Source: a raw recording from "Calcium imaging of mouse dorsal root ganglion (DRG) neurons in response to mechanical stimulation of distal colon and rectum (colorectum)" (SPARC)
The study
The authors remove mouse colorectum with its spinal nerves and DRGs (T12 to S1), keep them in warm Krebs solution, stimulate the colorectum mechanically or chemically, and image the attached ganglia to locate the responding neurons.

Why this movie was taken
It is one of many recordings made across ganglia and stimuli, and was not chosen for what it shows. It films the T13 ganglion of a male mouse, 18.7 weeks, zymosan group. VGLUT2 sensory neurons express GCaMP6f (brighter when calcium rises); only a small share serve the colon. The stimulus, read from the file name, is fluid flow along the colorectal lining (mucosal shear); its onset is not recorded. Top: widefield fluorescence, reduced in size. Bottom: same field, aligned, each spot's rise over its baseline relative to its surroundings (black none, white 4%), lightly smoothed; it hides whole-field changes, and focus shifts, movement or debris can light it up. Rings or crescents during tissue shifts are probably dust on the optics. 175 frames, one in 12 of 2100, so brief events can be missed. No time stamps (complete recordings of this series last about 30 to 35 s); no scale.

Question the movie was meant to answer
Do any neurons in this ganglion change their calcium signal during mucosal shear, and if so which, when and how?

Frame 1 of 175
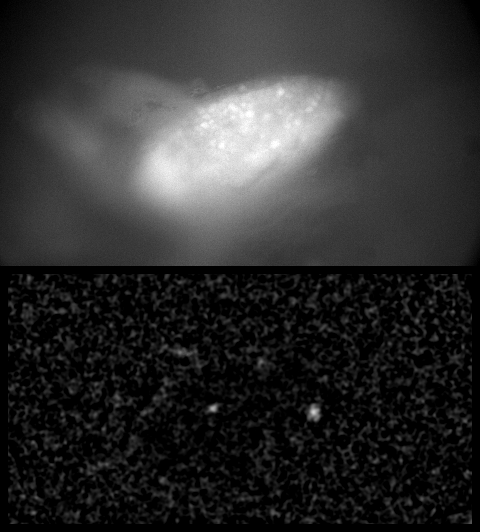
The T13 ganglion houses the cell bodies of sensory neurons whose peripheral axons reach the body and viscera and whose central branches enter the spinal cord. Only a few of them serve the colon. When flow shears the mucosa, mechanically gated channels in those endings should depolarise them, and spikes should travel up the nerve to the soma. There, voltage-gated calcium channels open and GCaMP6f brightens within a fraction of a second, then dims more slowly as calcium is cleared. The experiment asks which somata do this; zymosan, used elsewhere to inflame the colon and sensitise its afferents, may have changed their thresholds.

The ganglion is an elongated body with dimmer nerve or root tissue at one end, and many VGLUT2 somata stand out as bright spots, especially in its upper half. That resting brightness reflects GCaMP6f expression, depth and focus as well as calcium, so bright cells are not necessarily active. Most of the population sits near baseline. Two spots already exceed it: a compact, soma-sized one among the central somata, and one near the lower margin, away from the nerve tissue, that is about twice a soma's width and so is more likely a deep, defocused cell or something other than one neuron. They could be spontaneously active neurons or decaying transients, but one frame cannot exclude movement or focus, nor link them to shear.

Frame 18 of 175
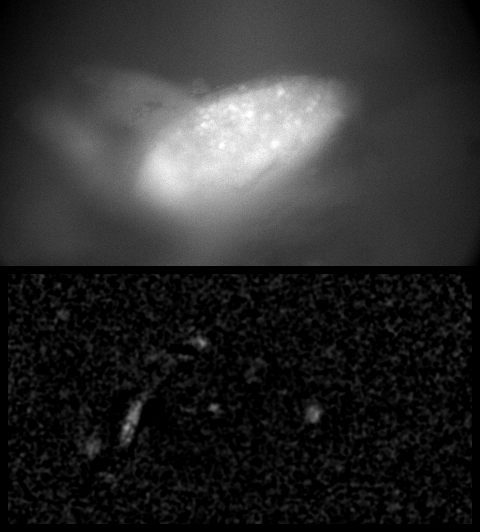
Two candidate sources already hold raised GCaMP6f signals over roughly the first three seconds, and they behave differently. The central neuron does not simply stay high: its signal climbs in uneven steps to nearly 6% above baseline around frames 7 to 11, then falls to about 2% by frames 16 to 18, a little over a second later. This fits bursts of spikes that add calcium faster than pumps and exchangers clear it, followed by a pause. The broad source at the lower margin declines smoothly from the first second, losing a third or more of its signal by frame 18. That is clearance without visible renewal, so nothing here suggests continuing spikes in it.

The streaks along the ganglion's nerve-facing border are probably not neuronal firing: they follow the tissue edge, weaken and return, as the adjacent nerve tissue moves or changes focus. The ganglion itself is almost still, moving by only about 1% of a soma's width, too little to create or remove a signal this large in the central cell. Its calcium therefore probably did change. Both sources were raised at the start, so a shear response cannot be told from ongoing activity.

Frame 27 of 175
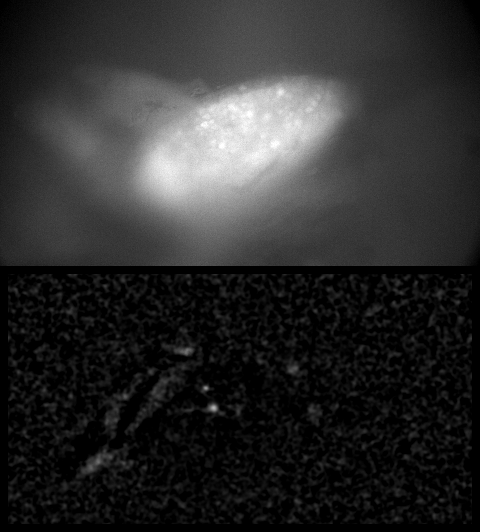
Several neurons brighten almost together while the ganglion stays still. The central candidate recovers, to about 4 to 5% at frames 19 and 23, and is still raised at 27. A compact spot beside it, next to a bright soma, emerges at frame 20, reaches about 6% at 25 roughly a second later and halves by 27. A weaker neighbour, on the far side of the bright soma next to the central candidate, rises from 19 and peaks at 22 to 23. A faint, diffuse one lies farther along the ganglion and peaks at 25. Fast rises and slower falls are what short spike bursts produce, and near-coincident onsets could mean shared input, coupling between neighbours, or chance.

Movement explains them poorly. The nerve-facing edge changes as they appear, but the ganglion's position varies by only about 1% of a soma's width and its other bright somata keep their brightness and sharpness. A slight local change in focus cannot be fully excluded.

The lower-margin source continues its slow decline, to roughly a third of its starting level, and is not yet at baseline. Nothing ties any of these signals to shear.

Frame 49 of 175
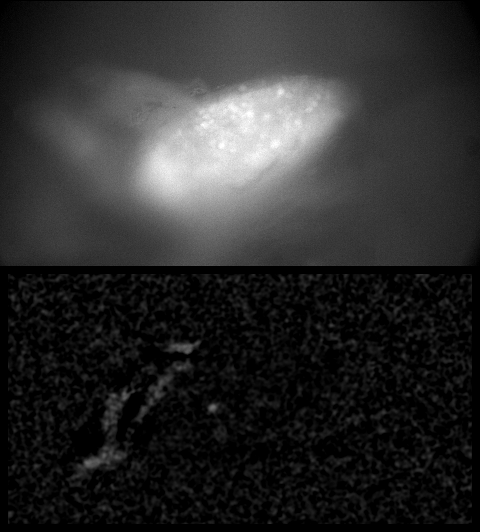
The central candidate keeps switching between raised and lower calcium. It falls to about 1.5% at frame 31, is back above 4% at 34 to 36, then declines over roughly a second and a half to below 1% by 43, and partly returns at 49. Intermittent spike bursts with clearance between them fit this best. All but the last change happen while the ganglion is still, so movement cannot account for them. Its compact neighbour rises a second time at 30 and then fades to background by about 38, as a cell firing one more, smaller burst would. The lower-margin source reaches baseline by about 40.

The ganglion then moves. From frame 44 it is displaced towards its upper margin, by about a seventh of a soma's width by 49, and the nerve-facing border brightens strongly as nerve and ganglion part slightly. Tension arriving along the nerve from the colorectum could do this, perhaps from the flow itself or a contraction.

The central cell's brief return at 49 comes under a second after that movement begins, so a response cannot be excluded, but its earlier bursts came without any such movement. No other soma clearly joins.

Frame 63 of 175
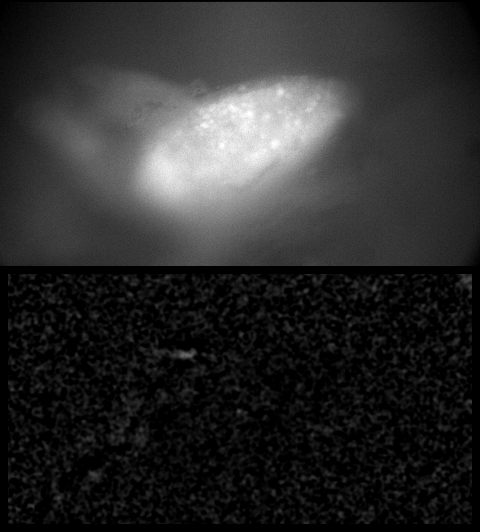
The central candidate falls silent for its longest stretch so far. Its GCaMP6f signal is still compact at frame 51, has halved by 54 and reaches baseline around 59 to 60, about two seconds after its last peak. If the cell was firing, its spikes have probably stopped, and the somatic calcium is being pumped out at a plausible rate for GCaMP6f. By 63 it has not returned.

The ganglion has not settled: it is held away from its resting position and drawn farther, to about a quarter of a soma's width by frame 54, and stays there through 63. The nerve-facing border fades meanwhile, so that border signal marks nerve and ganglion moving against each other and not how far the ganglion lies from rest. A hold this steady suggests maintained tension along the nerve, perhaps from the stimulated colorectum. The short streak left where nerve tissue meets the ganglion's upper margin lies by surface debris and is probably movement.

No soma clearly brightens over about two seconds of maintained displacement, so nothing here points to an immediate response to shear or stretch.

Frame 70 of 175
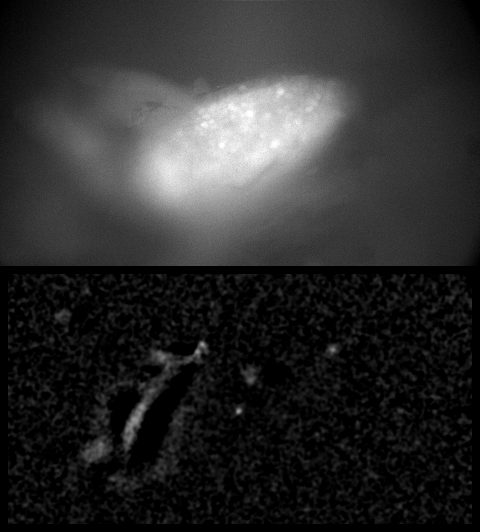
A different central neuron now lights up. The spot that appears at frames 61 to 64 lies three to four soma widths from the earlier central candidate, on the other side of the bright soma between them, at the site of the weaker neighbour that brightened around frame 22. The ganglion moves by far less than that distance, so this is a second cell firing again and not the first one returning. It rises to about 3% within a second and reaches nearly 4% at 70, while the first cell stays at baseline.

Another neuron near the far upper margin begins to rise at about the same time, faintly from 61 to 64 and clearly from 67 to 68. Both start while the ganglion is held steadily displaced, so their onsets are not caused by sudden movement.

The ganglion is then released. Between frames 68 and 70, under half a second, it drops nearly all the way back to its resting position, and the border bands swell as nerve and ganglion part again. The diffuse spot at a bright soma above the central cells emerges only with this release and is probably displacement or focus. If the displacement marks the flow, both neurons began about three seconds into it, late for a direct mucosal response.

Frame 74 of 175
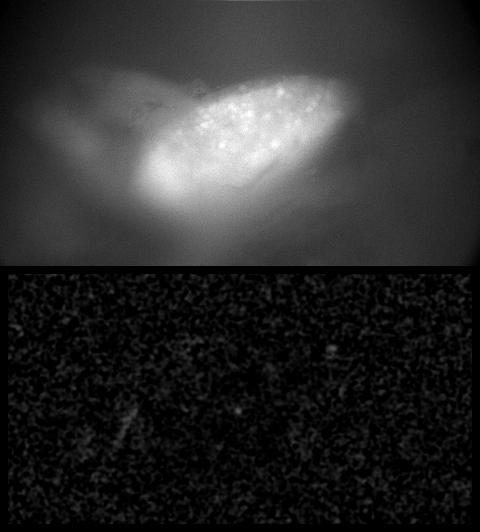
The nerve tissue settles against a ganglion that is already almost back at rest. The nerve-facing border signal peaks at frame 71, breaks up by 73 and is only a thin trace at 74, while its dark flanks vanish. Over the same frames the ganglion creeps through the last small fraction of a soma's width to its resting position. The quick release is therefore over, and what remains is slower easing of the nerve and its attachments, as elastic tissue does when tension is removed.

The diffuse spot at the bright soma above the central cells brightens and disappears with the border, supporting displacement or focus. The second central neuron outlasts the movement and dims gradually, as a soma clearing calcium while its firing slows might. The neuron near the far upper margin also remains raised, a little lower than before. Because both were bright before the release and stay bright after it, movement did not create them, though it may have added a little. Neither is tied to shear.

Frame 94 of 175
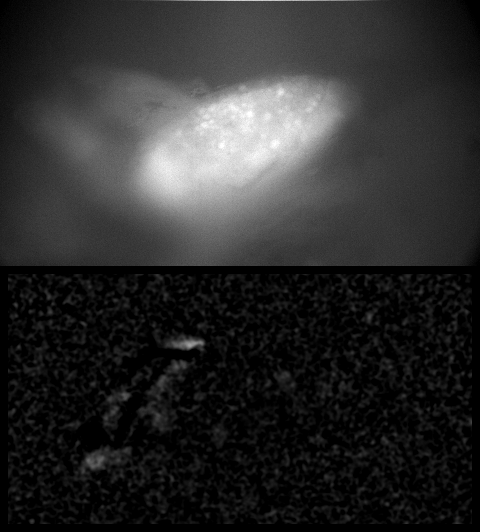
The two active neurons return towards baseline at different times while the ganglion lies still. The second central cell is still raised at frame 77 and is close to baseline by 80 to 81. The far upper-margin cell brightens again, to its peak of over 4% at 78, then weakens from 84 and fades to background by about 92. From its first rise in the low 60s its signal has lasted five to six seconds, longer than one brief burst, so it probably kept firing or fired repeatedly before calcium was cleared.

Throughout, the ganglion keeps within about 1% of a soma's width of its resting position. Movement therefore cannot explain either signal, and the upper cell's second peak, well after the release, makes it a convincing neuronal event despite its place at a tissue edge.

The nerve-facing border brightens at 77, turns dark by 84 to 87, brightens at 91 and darkens again at 94 with bright flanks, so the nerve tissue is moving or refocusing against a still ganglion. The faint, diffuse patch among the somata at 94 accompanies that and is probably displacement. Nothing ties either cell to shear.

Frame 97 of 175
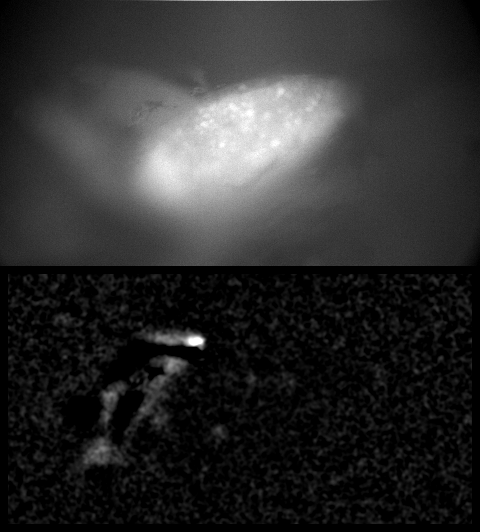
The whole ganglion is displaced again, towards its upper margin, and its nerve tissue with it. The ganglion is at rest at frame 94, starts to move at 95 to 96 and has gone about a tenth of a soma's width by 97. The paired bright and dark bands along the nerve-facing border strengthen steadily over the same frames, most of all where the nerve meets the ganglion's upper margin, while debris on the nerve comes into sharper view. Tissue sliding or tilting through focus would do this; firing would raise calcium in separate somata rather than brighten one side of an edge and darken the other. The start resembles the displacement that began around frame 44, so the same force may be acting again: flow or pressure in the colorectum pulling on the nerve, or a contraction of its wall.

The patch among the somata fades towards background by 97 while the border intensifies, so it does not simply track that movement, but it is too faint to count as a neuron. A small spot nearer the lower margin becomes slightly more distinct by 96 to 97; it is weak and appears during motion, so it needs to outlast the shift. No soma shows a convincing calcium response.

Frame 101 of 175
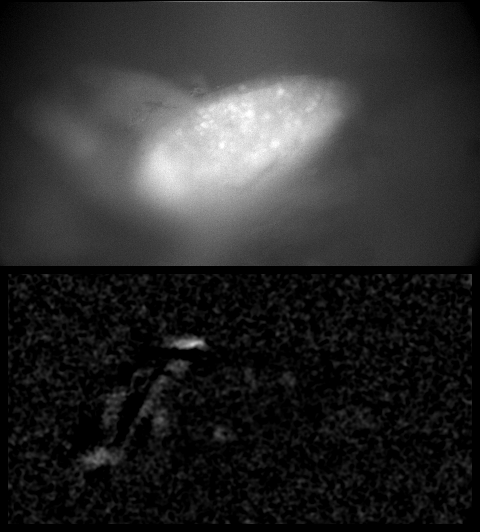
The ganglion is held in its displaced position and is not easing back. It lies about a seventh of a soma's width from rest at frame 98 and is still there at 101. The paired bands along the nerve-facing border weaken step by step, fastest where the nerve meets the ganglion's upper margin, and debris on the nerve loses sharpness again. The nerve is therefore probably catching up with the ganglion, or the two are coming into the same focus, under a force that is being maintained. The earlier displacement behaved in the same way, its border signal fading while the ganglion stayed away from rest.

The small spot nearer the lower margin does not fade with the border. It persists and looks slightly more distinct by 100 to 101, which could be a slow calcium rise in one soma, but it appeared with the displacement and the ganglion is still displaced, so a changed view of fixed tissue remains as likely. A diffuse patch just inside the border also lingers and lies too close to the moving edge to trust. The faint marks among the upper somata barely exceed background, so no clear response to shear has appeared.

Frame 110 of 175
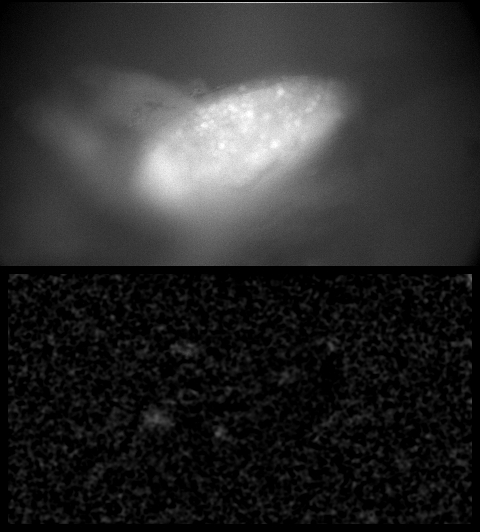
The ganglion is drawn farther from rest and held there, even as its border goes quiet. Its displacement grows to about a quarter of a soma's width by frame 105 and stays there to 110. The banding along the nerve-facing border collapses by 103, returns faintly and is almost gone by 109 to 110, so nerve and ganglion now move as one. Faint rings over the somata fit this: they are probably dust on the optics, exposed as the tissue lies in a new place. Steady tension on the nerve for more than two seconds would explain the hold.

The small spot nearer the lower margin and the diffuse patch inside the border both persist. They arose with this displacement and have lasted as long as it has, so they cannot be said to outlast the movement. Either could be modest calcium entry into a deep soma or simply a different view of unevenly bright tissue; the spot, being nearer a soma's size, is the better candidate.

A diffuse spot among the upper cells sharpens around 103 to 105, then fades, plausibly a brief calcium rise. The trace near the far upper margin sits beside a dark patch, suggesting displacement. None can be tied to shear.

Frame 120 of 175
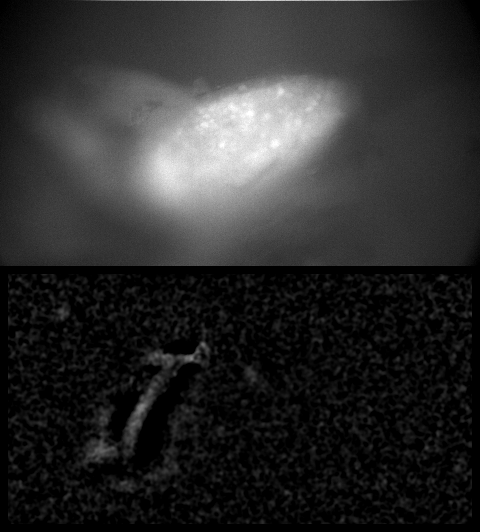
The ganglion is let go in two steps. At frames 111 to 112 it slips back from about a quarter to a seventh of a soma's width from rest, holds there to 119, and at 120 drops most of the remaining way in a single frame interval, about a fifth of a second. The border banding that broadens at 119 to 120 and reaches the upper margin, where the nerve joins, therefore accompanies a return and not a new pull. It has the same form as the bands at frames 69 to 71, when the ganglion was last released. The whole displacement has lasted a little over four seconds, as that one did, so a repeated and similar force, perhaps each spell of flow, probably acts on the nerve.

The diffuse patch inside the border stretches alongside it as bands form, and a dark band replaces it by 120, which favours displaced tissue over a deep neuron. The small spot nearer the lower margin weakens from 112 as the ganglion slips back, so it may have been a changed view of the tissue, though calcium returning to baseline would look the same. A faint patch among bright upper somata at 120 coincides with the release and is probably displacement. No neuron shows a convincing response to shear.

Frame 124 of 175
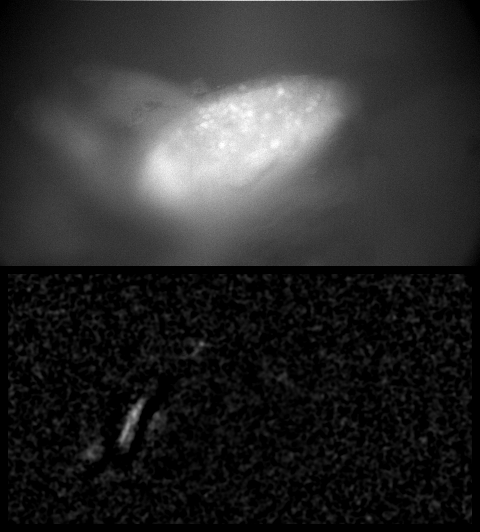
The ganglion is nearly home and creeps through the last few hundredths of a soma's width, while its border settles unevenly. The banding along the nerve-facing border peaks at frame 121, weakens at 122 and drops sharply by 123. It almost clears where the nerve meets the upper margin. Farther down that end, a narrow bright band persists and even intensifies slightly, so nerve and root probably relax at different rates after the tension is removed; uneven refocusing would look similar. The fast drop followed by a slow tail is how an elastic tissue with some viscous drag recovers.

The faint patch among the bright upper somata peaks at 121, fades at 122 and is gone by 123. This rise and fall of about half a second could suit a brief calcium transient, but its match to the border movement supports displacement. The diffuse patch inside the border re-emerges at 124 as the dark band narrows, again behaving as part of the moving edge rather than a deep neuron. No soma keeps a raised GCaMP6f signal after the release, so there is still no convincing response to shear.

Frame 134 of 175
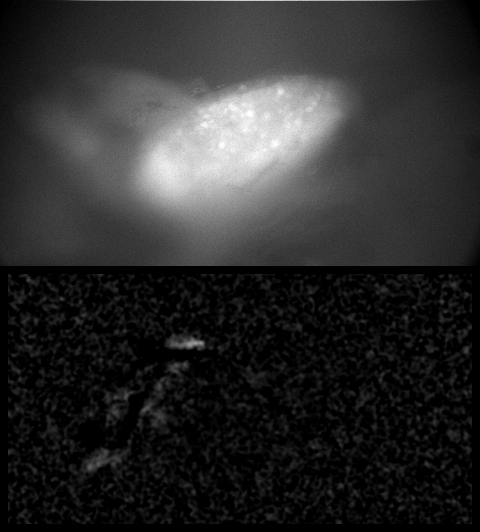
The ganglion finishes settling and a new displacement then begins. It eases to its resting position by about frame 130, while the narrow band along its nerve-facing border strengthens to 127 and weakens to 132, so this band reports nerve tissue moving against a ganglion that is nearly still. From 133 to 134 the ganglion starts to move towards its upper margin again. A dark band has by then replaced the bright one, and a bright streak with a dark partner appears where the nerve meets the upper margin, the same pattern that opened the displacements around frames 45 and 96. The reversal therefore separates relaxation from renewed pull. Tension returning along the nerve fits this, though uneven refocusing may contribute. Firing cannot readily explain paired bright and dark edges.

The diffuse patch inside the border strengthens as the band fades at 131 to 132, then merges into the new pattern, again behaving as moving tissue. A very faint patch among the bright upper somata at 134 appears with the movement, so displacement remains its likeliest cause. The two central cells and the far upper-margin cell stay near baseline.

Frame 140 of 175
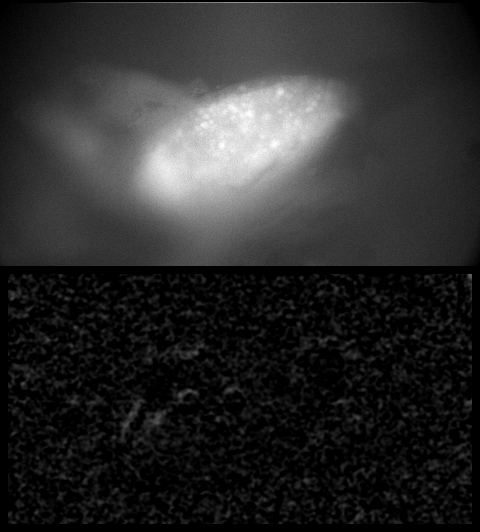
The ganglion is pulled progressively farther from rest, for the third time. It jumps to about a tenth of a soma's width at frame 135 and to over a quarter by 137 to 138, and stays there at 140. The paired bands along its nerve-facing border strengthen to 135 to 136, most where the nerve meets the upper margin, then weaken and almost vanish at 139; a thin band returns at 140. The fading border does not mean that tension has eased, because nerve and ganglion are now displaced together.

Two matching crescents that appear over the somata around 137 to 138, and remain as the border clears, confirm it. They are probably dust on the optics, exposed as the whole ganglion lies away from where it began, and not paired neurons firing.

The faint patch among the bright upper somata is clearest at 135 and gone by about 137, tracking the start of the pull. The diffuse patch inside the border outlasts most of the banding, as it did during the second displacement, so it goes with the displaced position, though a deep calcium signal is not fully excluded. No soma shows a convincing response within the first second or so of this pull.

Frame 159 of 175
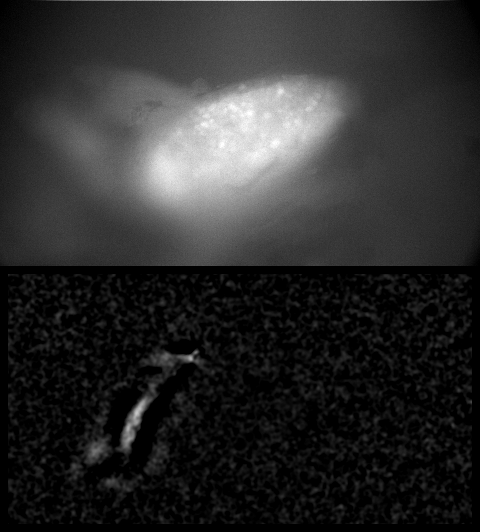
The ganglion reaches its largest displacement, is held there for over two seconds, and is then let go. It steps to about 40% of a soma's width from rest at frame 142, stays to 155, and falls back between 156 and 158. The strong paired bands that form along its border at 158 to 159, and the vanishing crescents, belong to this return and not to a new pull.

A spot beside a bright central soma appears at 142 to 143, is strongest at 143 to 147 at over 3%, then drops to about half and lingers until the ganglion is released. It lies more than four soma widths from both central cells seen earlier, so it is neither of them firing again. A short spike burst during the stretch is possible. But its onset coincides with the step in displacement, it has the drawn-out shape of the neighbouring crescents, and in a distension recording of this ganglion the same place brightens whenever the ganglion is far displaced. Dust or a changed view of the tissue therefore explains at least part of it. Only the extra brightness at 143 to 147, while the ganglion held still, could be calcium.

The diffuse patch inside the border lasts until the return, then gives way to a dark band. No other soma brightens.

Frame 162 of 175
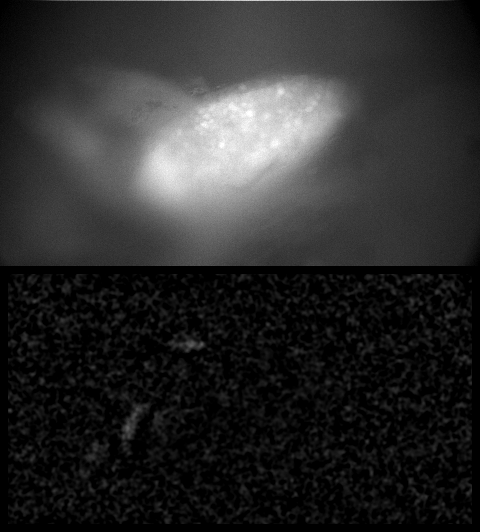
The border settles after the ganglion's return, while the ganglion itself drifts only slowly through the last part of its way back. It lies less than a tenth of a soma's width from rest and hardly moves between frames 160 and 162. The paired bands along the nerve-facing border hold steady to 160, then collapse first where the nerve meets the upper margin (161) and only afterwards farther down that end, leaving a faint streak by 162. As at 121 to 124, the two ends recover out of step, so nerve and root probably relax at different rates once tension is gone, although uneven refocusing could contribute.

At the upper margin, a weak bright streak now replaces the dark patch seen at 159. Debris there looks sharper while debris farther out on the nerve blurs, so this corner has probably overshot slightly or returned through a different focus.

No soma is left bright after the release. Stretch severe enough to excite axons might have done so, but neither that nor a response to shear is visible here.

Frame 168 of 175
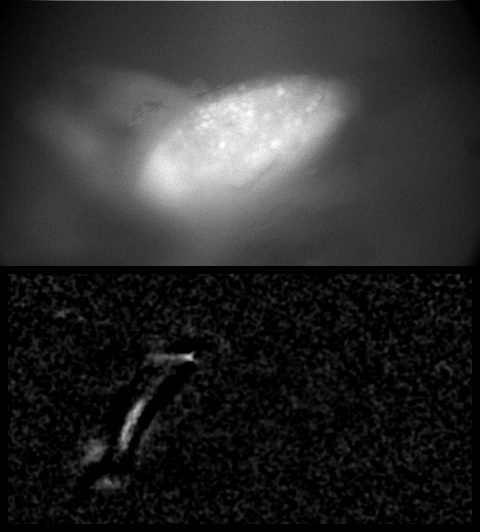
The nerve tissue shifts again, but the ganglion does not follow it this time. The ganglion continues to drift slowly home, from about 6% to 3% of a soma's width from rest between frames 163 and 168, with none of the sudden travel seen in the three earlier displacements. The bands along the nerve-facing border are nearly quiet at 163, reappear at 164 where the nerve meets the upper margin, spread down that end by 165 and strengthen to 168. They have the form seen during each release, so they probably show nerve and root continuing to relax or tilt against the ganglion after tension ended, and not a new pull on it. The nerve debris sharpens while the somata keep their sharpness, which places the change in the nerve.

The diffuse patches that appear on the nerve side of the border arise with the bands and hold steady with them, so they are probably shifted nerve or root tissue, not somata filling with calcium. Within the ganglion, no soma brightens over about a second. Since focus on the somata is unchanged, a moderate calcium rise there should have been visible.

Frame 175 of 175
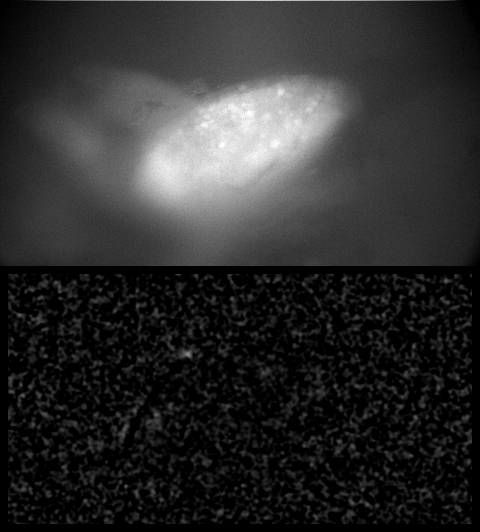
The nerve tissue eases back in about a second, beside a ganglion that is already at rest. The bands hold to frame 169, then collapse first where the nerve meets the ganglion's upper margin (170 to 171), while the band farther down that end fades more slowly and is almost gone by 175. The ganglion barely moves meanwhile. The order matches frame 161 and suggests that the nerve relaxes soonest at that corner, although refocusing could mimic it. The patches on the nerve side fade with the band, as shifted tissue would. The small spot left at that corner lies on the nerve junction and is probably residual movement, and the faint trace among the upper somata barely exceeds noise.

Across the recording, at least three central neurons and one at the far upper margin gave credible calcium signals. Most of them came before the ganglion was first displaced, and the later ones occurred once each. If the three displacements, at about frames 45 to 68, 96 to 119 and 134 to 157, mark the flow, no neuron answered it repeatedly. No population response is visible, but sparse or very brief firing could have been missed.

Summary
Flow over the colonic lining can open mechanically gated channels in sensory endings. Spikes would then reach somata in the T13 ganglion, where calcium entry brightens GCaMP6f. Times assume a 30 to 35 s recording.

Most somata stayed near baseline. One central cell fired in bursts from the start until about 8 s and once more near 9 s (frames 1 to 43, 49). A compact neighbour (20 to 38) and a second central cell (19 to 30) brightened almost together at about 4 s, with the ganglion still. The second central cell was active again at 61 to 80, and a far upper-margin cell at about 61 to 92. A broad lower-margin source only declined, reaching baseline near 7 s (frame 40).

The whole ganglion was displaced three times, by a quarter to 40% of a soma's width, for about four seconds each (frames 45 to 68, 96 to 119, 134 to 157). Each hold ended in a quick return.

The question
Several neurons changed their calcium signal, but none can be called a shear responder. Stimulus onset is unrecorded, but the displacements probably mark it: distension recordings of this and another T13 ganglion show four such plateaus, broadly growing as the pressure steps would. If so, the first bursts came before any flow. The first central cell's return at 49 followed the first displacement by under a second. The second central and upper-margin cells began about three seconds into it and outlasted it. None repeated at the second or third. A spot at 142 to 156 tracked displacement and is probably partly dust. No population response was visible; brief or sparse activity may have been missed. Few responders are expected, since mucosal afferents are only about 4% of mechanosensitive splanchnic afferents [PMC6288476].

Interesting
1. Ganglion displacement may report the stimulus. I am confident of the three plateaus, moderately so that they reflect flow or pressure; colorectal contractions could also pull the nerve. Record valve timing and luminal pressure with the ganglion, then repeat with smooth muscle relaxed.

2. Neighbouring cells fired almost together around frames 19 to 25 in a still ganglion. They may be spontaneously active, as neurons are in inflamed paw models [PMC11017743], perhaps after zymosan. Confidence is good that they are separate cells, low on the cause. Record without stimulus at full frame rate, block the nerve with lidocaine, and compare with saline mice.

3. The far upper-margin cell rose during the first displacement and outlasted it by over four seconds. The same place also brightened for several seconds in a distension recording of this ganglion. It could be a mesenteric or other high-threshold afferent answering stretch; mesenteric afferents are about half of mechanosensitive splanchnic afferents [PMC6288476]. Confidence is low, because it did not repeat here. Apply measured stretch to mesentery and nerve separately.

